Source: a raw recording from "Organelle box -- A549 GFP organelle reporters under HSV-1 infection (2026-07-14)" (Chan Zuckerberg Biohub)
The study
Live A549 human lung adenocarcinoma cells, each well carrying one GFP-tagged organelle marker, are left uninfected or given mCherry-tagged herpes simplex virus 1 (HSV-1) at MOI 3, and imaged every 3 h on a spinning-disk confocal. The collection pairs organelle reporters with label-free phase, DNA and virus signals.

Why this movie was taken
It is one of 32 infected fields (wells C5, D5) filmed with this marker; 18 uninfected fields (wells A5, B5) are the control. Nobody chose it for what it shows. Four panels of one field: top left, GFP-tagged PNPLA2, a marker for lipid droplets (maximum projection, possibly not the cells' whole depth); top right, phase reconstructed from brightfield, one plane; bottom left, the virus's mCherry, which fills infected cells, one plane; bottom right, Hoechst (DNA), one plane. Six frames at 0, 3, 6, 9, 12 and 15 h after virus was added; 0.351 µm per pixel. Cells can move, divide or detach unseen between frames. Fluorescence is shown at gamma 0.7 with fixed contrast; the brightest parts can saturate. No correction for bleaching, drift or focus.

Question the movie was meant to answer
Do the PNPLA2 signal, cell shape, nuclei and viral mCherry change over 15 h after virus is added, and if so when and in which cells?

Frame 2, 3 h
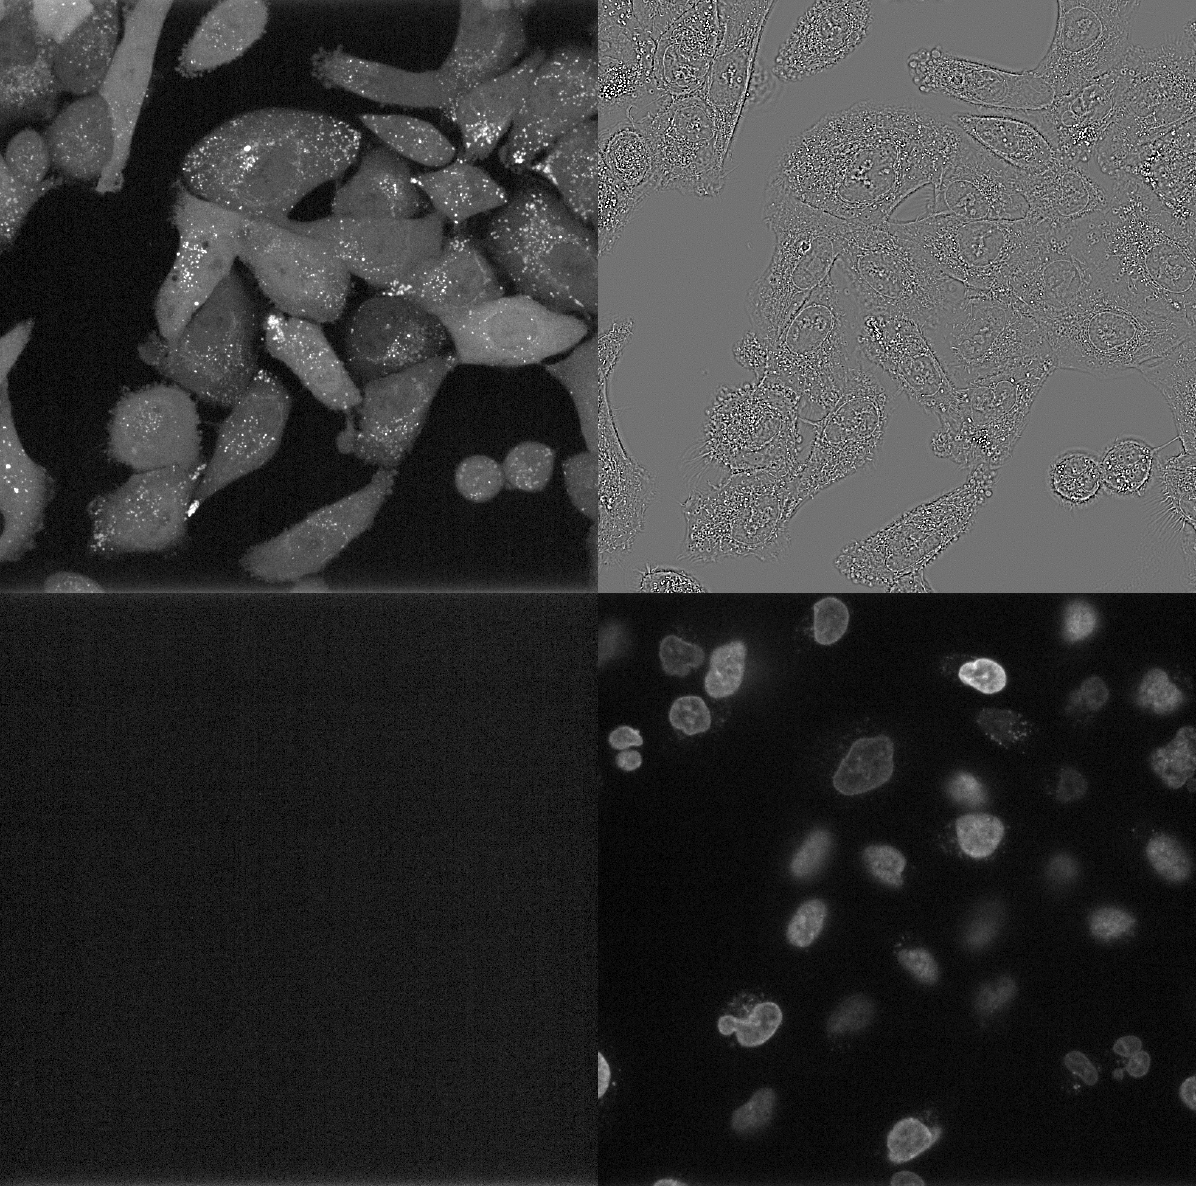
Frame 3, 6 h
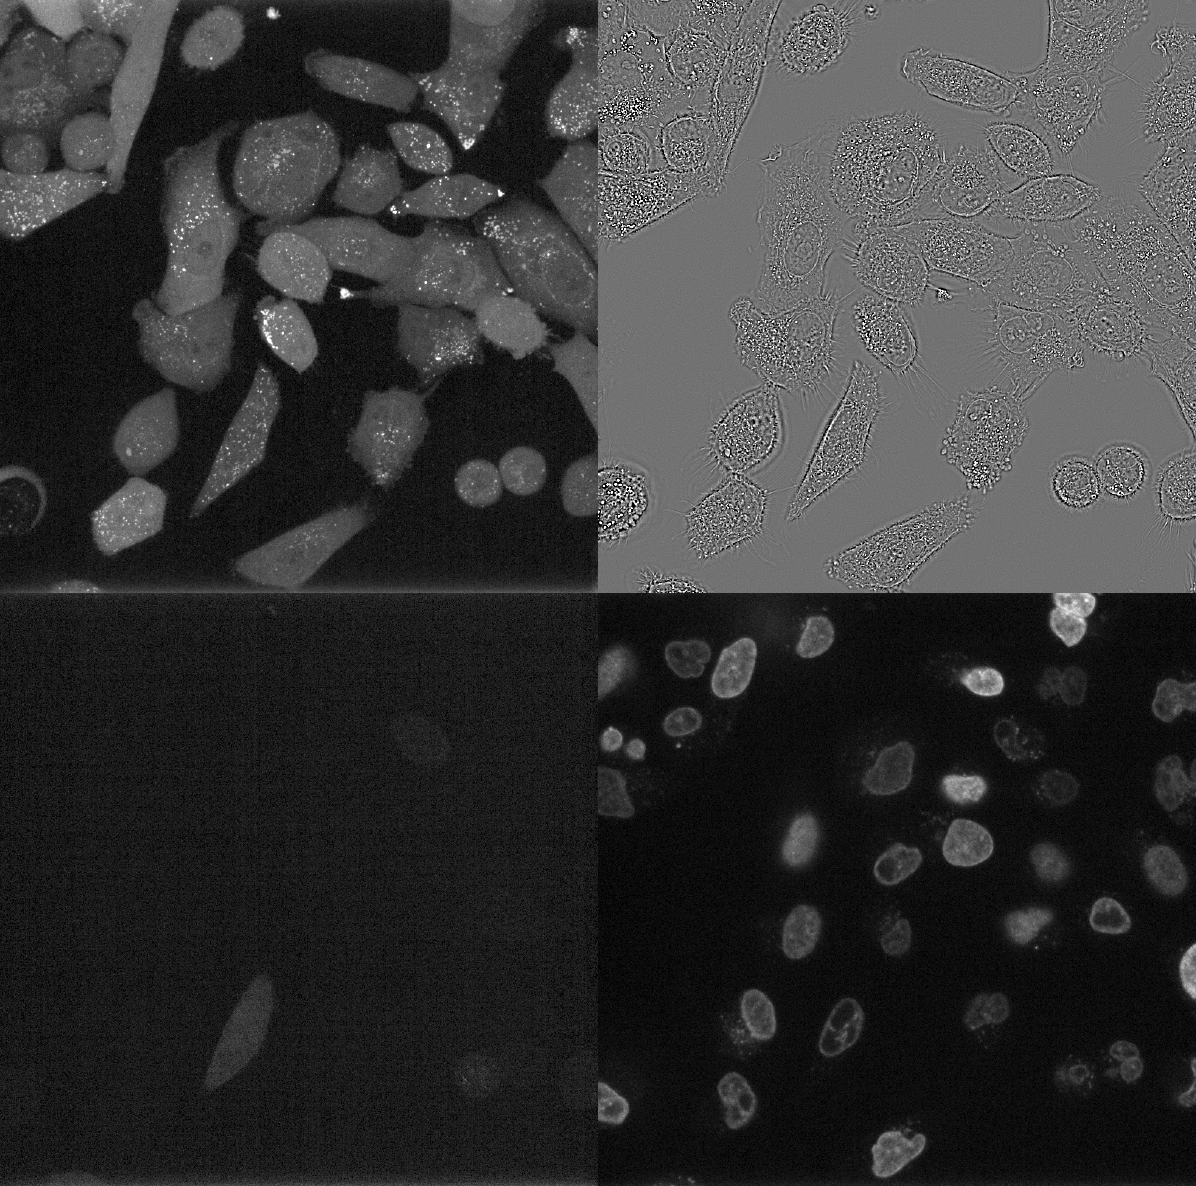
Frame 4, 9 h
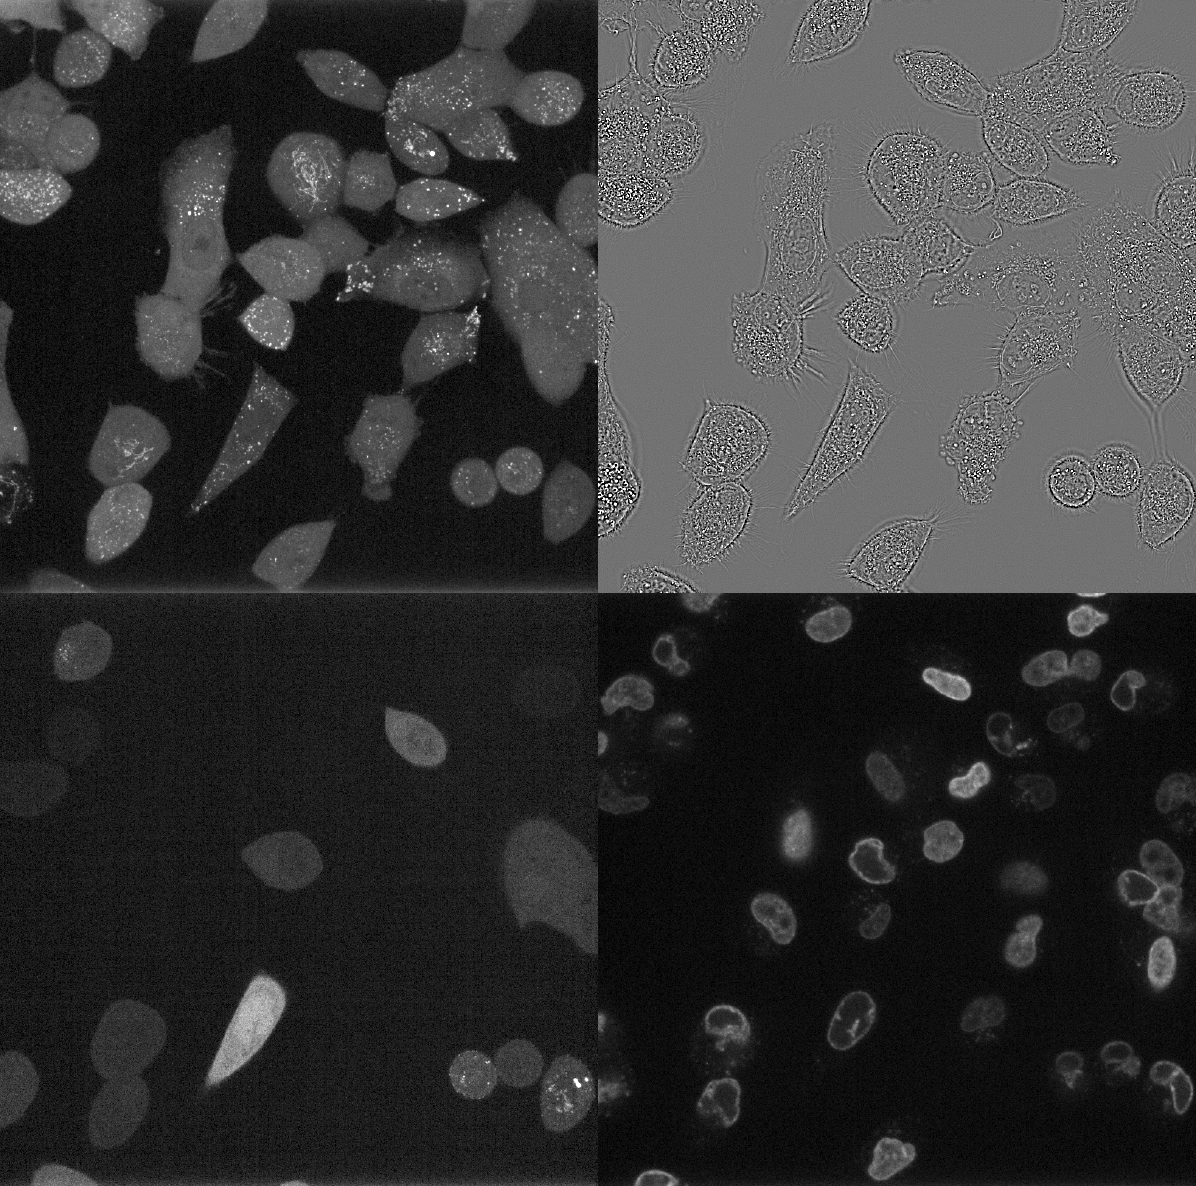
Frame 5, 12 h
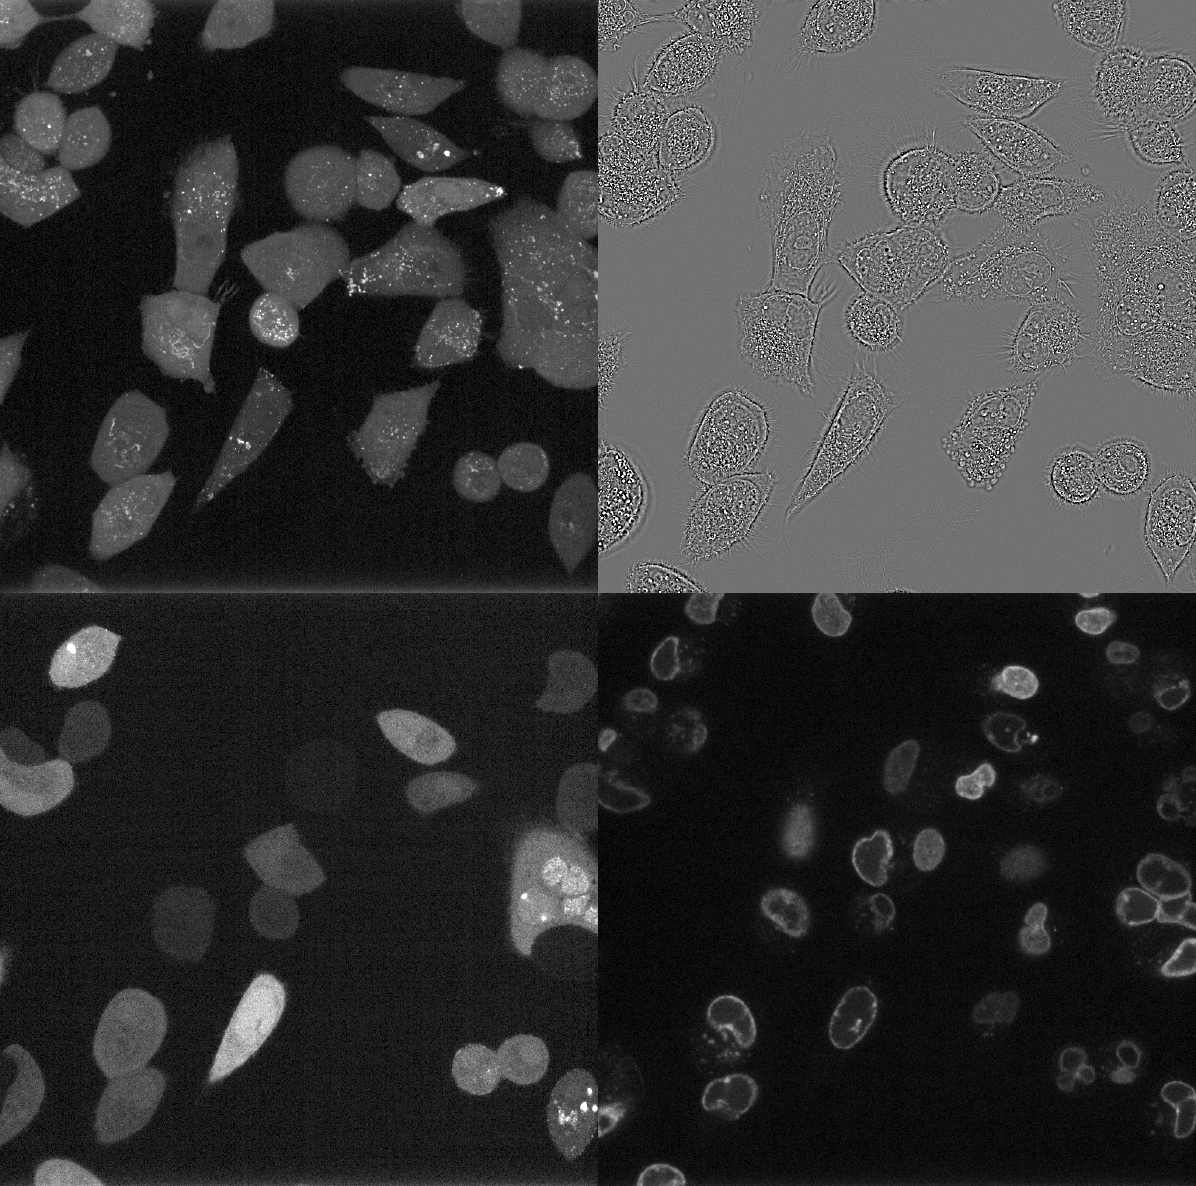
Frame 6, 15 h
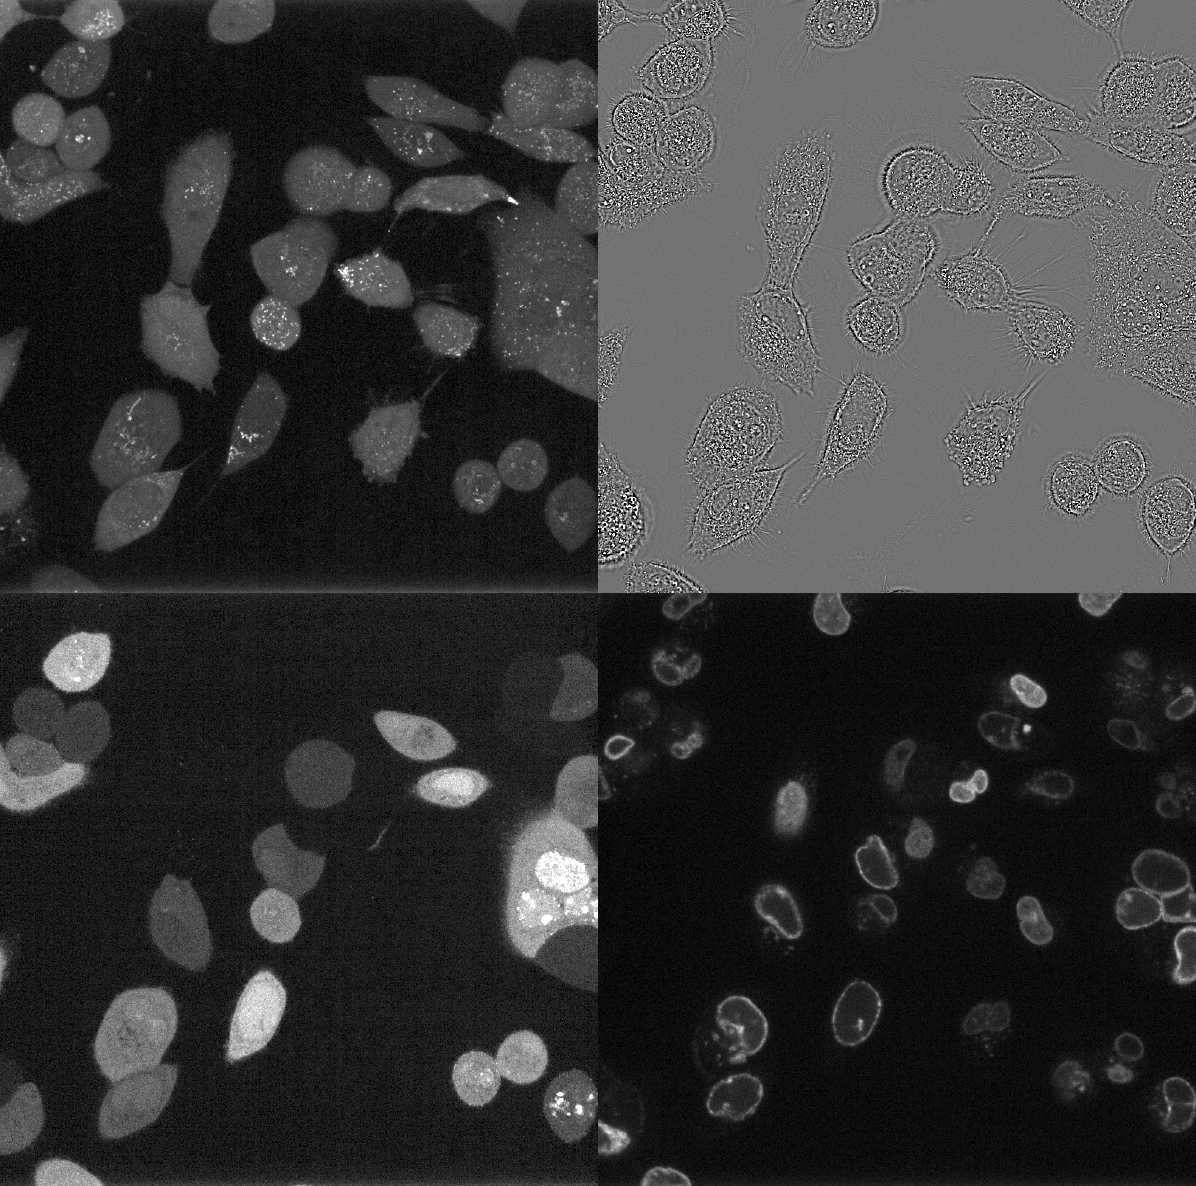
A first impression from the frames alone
Nuclei sharing one cytoplasm hold mCherry in different forms, and two domains become one mass. At 12 h one nucleus has two large mCherry-rich domains, while another nuclear region below holds separate small bright spots. At 15 h the two domains form a single mass nearly filling that nucleus, and the other still has several separate bodies. Known: replication compartments grow and coalesce, pushing chromatin to the rim. Inference: each nucleus may follow its own genome number or start time even when viral proteins are shared, which makes this cell a natural test of local versus cytoplasmic control.

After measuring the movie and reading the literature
Nuclei in one fused infected cell differ
In two of three fused herpes-infected lung cells examined, nuclei sharing one cytoplasm held the virus's red signal in different forms, compact spots in one and broad domains in another, and in one nucleus two broad domains became a single mass.

What is untested comes first: neither domains nor bodies carry a molecular label, viral genomes were not counted, and I did not measure across single-nucleus cells whether early chromatin margination predicts bodies.

The observation itself holds. At 12 h the upper nucleus of the right-hand fused cell contains two touching mCherry-rich lobes at 1.9 times cytoplasm, while the lower-left nucleus is at 1.4-1.5 times with two compact bodies inside its Hoechst rim. By 15 h the lobes form one mass. That mCherry is about 39% saturated, and no dip was found between the lobes even at 12 h, but Hoechst shows the change independently: two chromatin-poor holes with a bridge at 9 h, a partial bridge at 12 h, none at 15 h. This is one nucleus, in one plane.

The cells had separate histories. At 6 h the two nuclei lay in cells of different GFP brightness; by 9 h GFP and mCherry were even across one cell. GFP is a projection, but mCherry is not. The lower-left nucleus had chromatin at its rim before fusion and the upper one did not. In an independent well, C5 field 9, two cells also fused between 6 and 9 h and the nucleus that marginated first had bodies, the later one a grainy domain. In C5 field 2, a fused cell with three early nuclei and one late one shows nearly equal mCherry and no bodies. The pattern is thus 2 of 3 fused cells. Two uninfected movies have no signal.

It is tempting to say that infection age decides the form, and a third nucleus that went from diffuse to bodies between 12 and 15 h fits. Other cells speak against age alone. A cell already mCherry-positive by 6 h has no bodies at 12 or 15 h, a marginated nucleus in C5 field 2 stays diffuse, and in other cells bodies are present at or near mCherry onset. Different infecting genomes fit these cells about as well (35% against 40% for stage). What is supported is narrower: in these two cells, nuclei kept a difference that predates fusion, despite sharing cytoplasm. The first reader's "genome number or start time" is neither established nor excluded.

Growth and merger of compartments are known (PMC6546242), as are aggregates of tagged VP26 (PMC3432071); the record does not name the tag. What remains new is the side-by-side comparison in fused cells, at small numbers.

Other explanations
A. Form follows the infecting genome (mixed stock or variants of the tag), not age. For: bodies appear at or near mCherry onset in some cells, while others stay diffuse for up to 9 h; diffuse cells predominate. Against: N3 acquires bodies within one nucleus, though aggregating protein arriving from a neighbour could do this. About 35%.
B. Nuclear size, host-cell state or genome number sets the form; age order is coincidence in two cells. Not tested. About 15%.
C. Different depth of each nucleus in the single plane. Against: sharp Hoechst rims, persistence at 12 and 15 h, recurrence in another well. It could still hide bodies. About 5%.
D. Saturation or display scaling makes the merger. True in part for mCherry at 15 h; does not explain loss of the unsaturated Hoechst bridge. It could mask bodies in N1 at 15 h. Under 5% as the whole explanation.
E. Bodies outside nuclei: rejected for the two N2 bodies at 12 h; some bright bodies in the main lower-right cell do lie outside the Hoechst outline.
Projection: GFP is a maximum projection, so overlapping cells could mimic fusion; the single-plane mCherry, even across the cell at 9 h, argues against that. mCherry and Hoechst are single planes, not projected or averaged. Frames 3 h apart leave the merger itself unseen.

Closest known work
Nearest opened: PMC6546242 (passages), a review of HSV replication compartments. Same: compartments grow, move, merge and differ within one cell. Differs: passages read concern one nucleus, not nuclei sharing a cytoplasm.
PMC3432071 (passages opened): tagged VP26 forms nuclear aggregates depending on tag, cell type and progression of infection; these are not replication compartments. Same: compact nuclear bodies. Differs: no comparison of nuclei in a fused cell in the passages read; our tag is unknown.
PMC8537622 (passages opened): HSV syncytia often have no more than 10 nuclei; nothing found there on nuclei differing in stage.
PMC11915863 (passages opened): both mCherry-VP26 and promoter-driven mCherry HSV-1 exist, so either reporter is possible here.
PMC3269065: not available, known from citations only. PMC12262588, PMC8123221: search hits only, not opened.
Left as new: only the side-by-side difference between nuclei of a fused cell, with pre-fusion history, in 2 of 3 cells. Searches found no direct match, in open titles and abstracts only.

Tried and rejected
Automated nucleus/ring survey: unreliable for touching nuclei and small or edge cells; used for candidates and for within-nucleus 99th percentile/median only. mCherry profile across the lobes at 12 h: no dip. Body detector also flags cell corners and edges, so its totals are not used. "%in bodies" in a check misses bodies, most clearly at 15 h. The 15 h cytoplasm region for C5 field 2 in a check fell outside the cell; those ratios are discarded. A check failed on panel width and was redone as a check. The claim that infection age decides the form, made in the first version of this report, is narrowed because of the single-nucleus cells in checks.

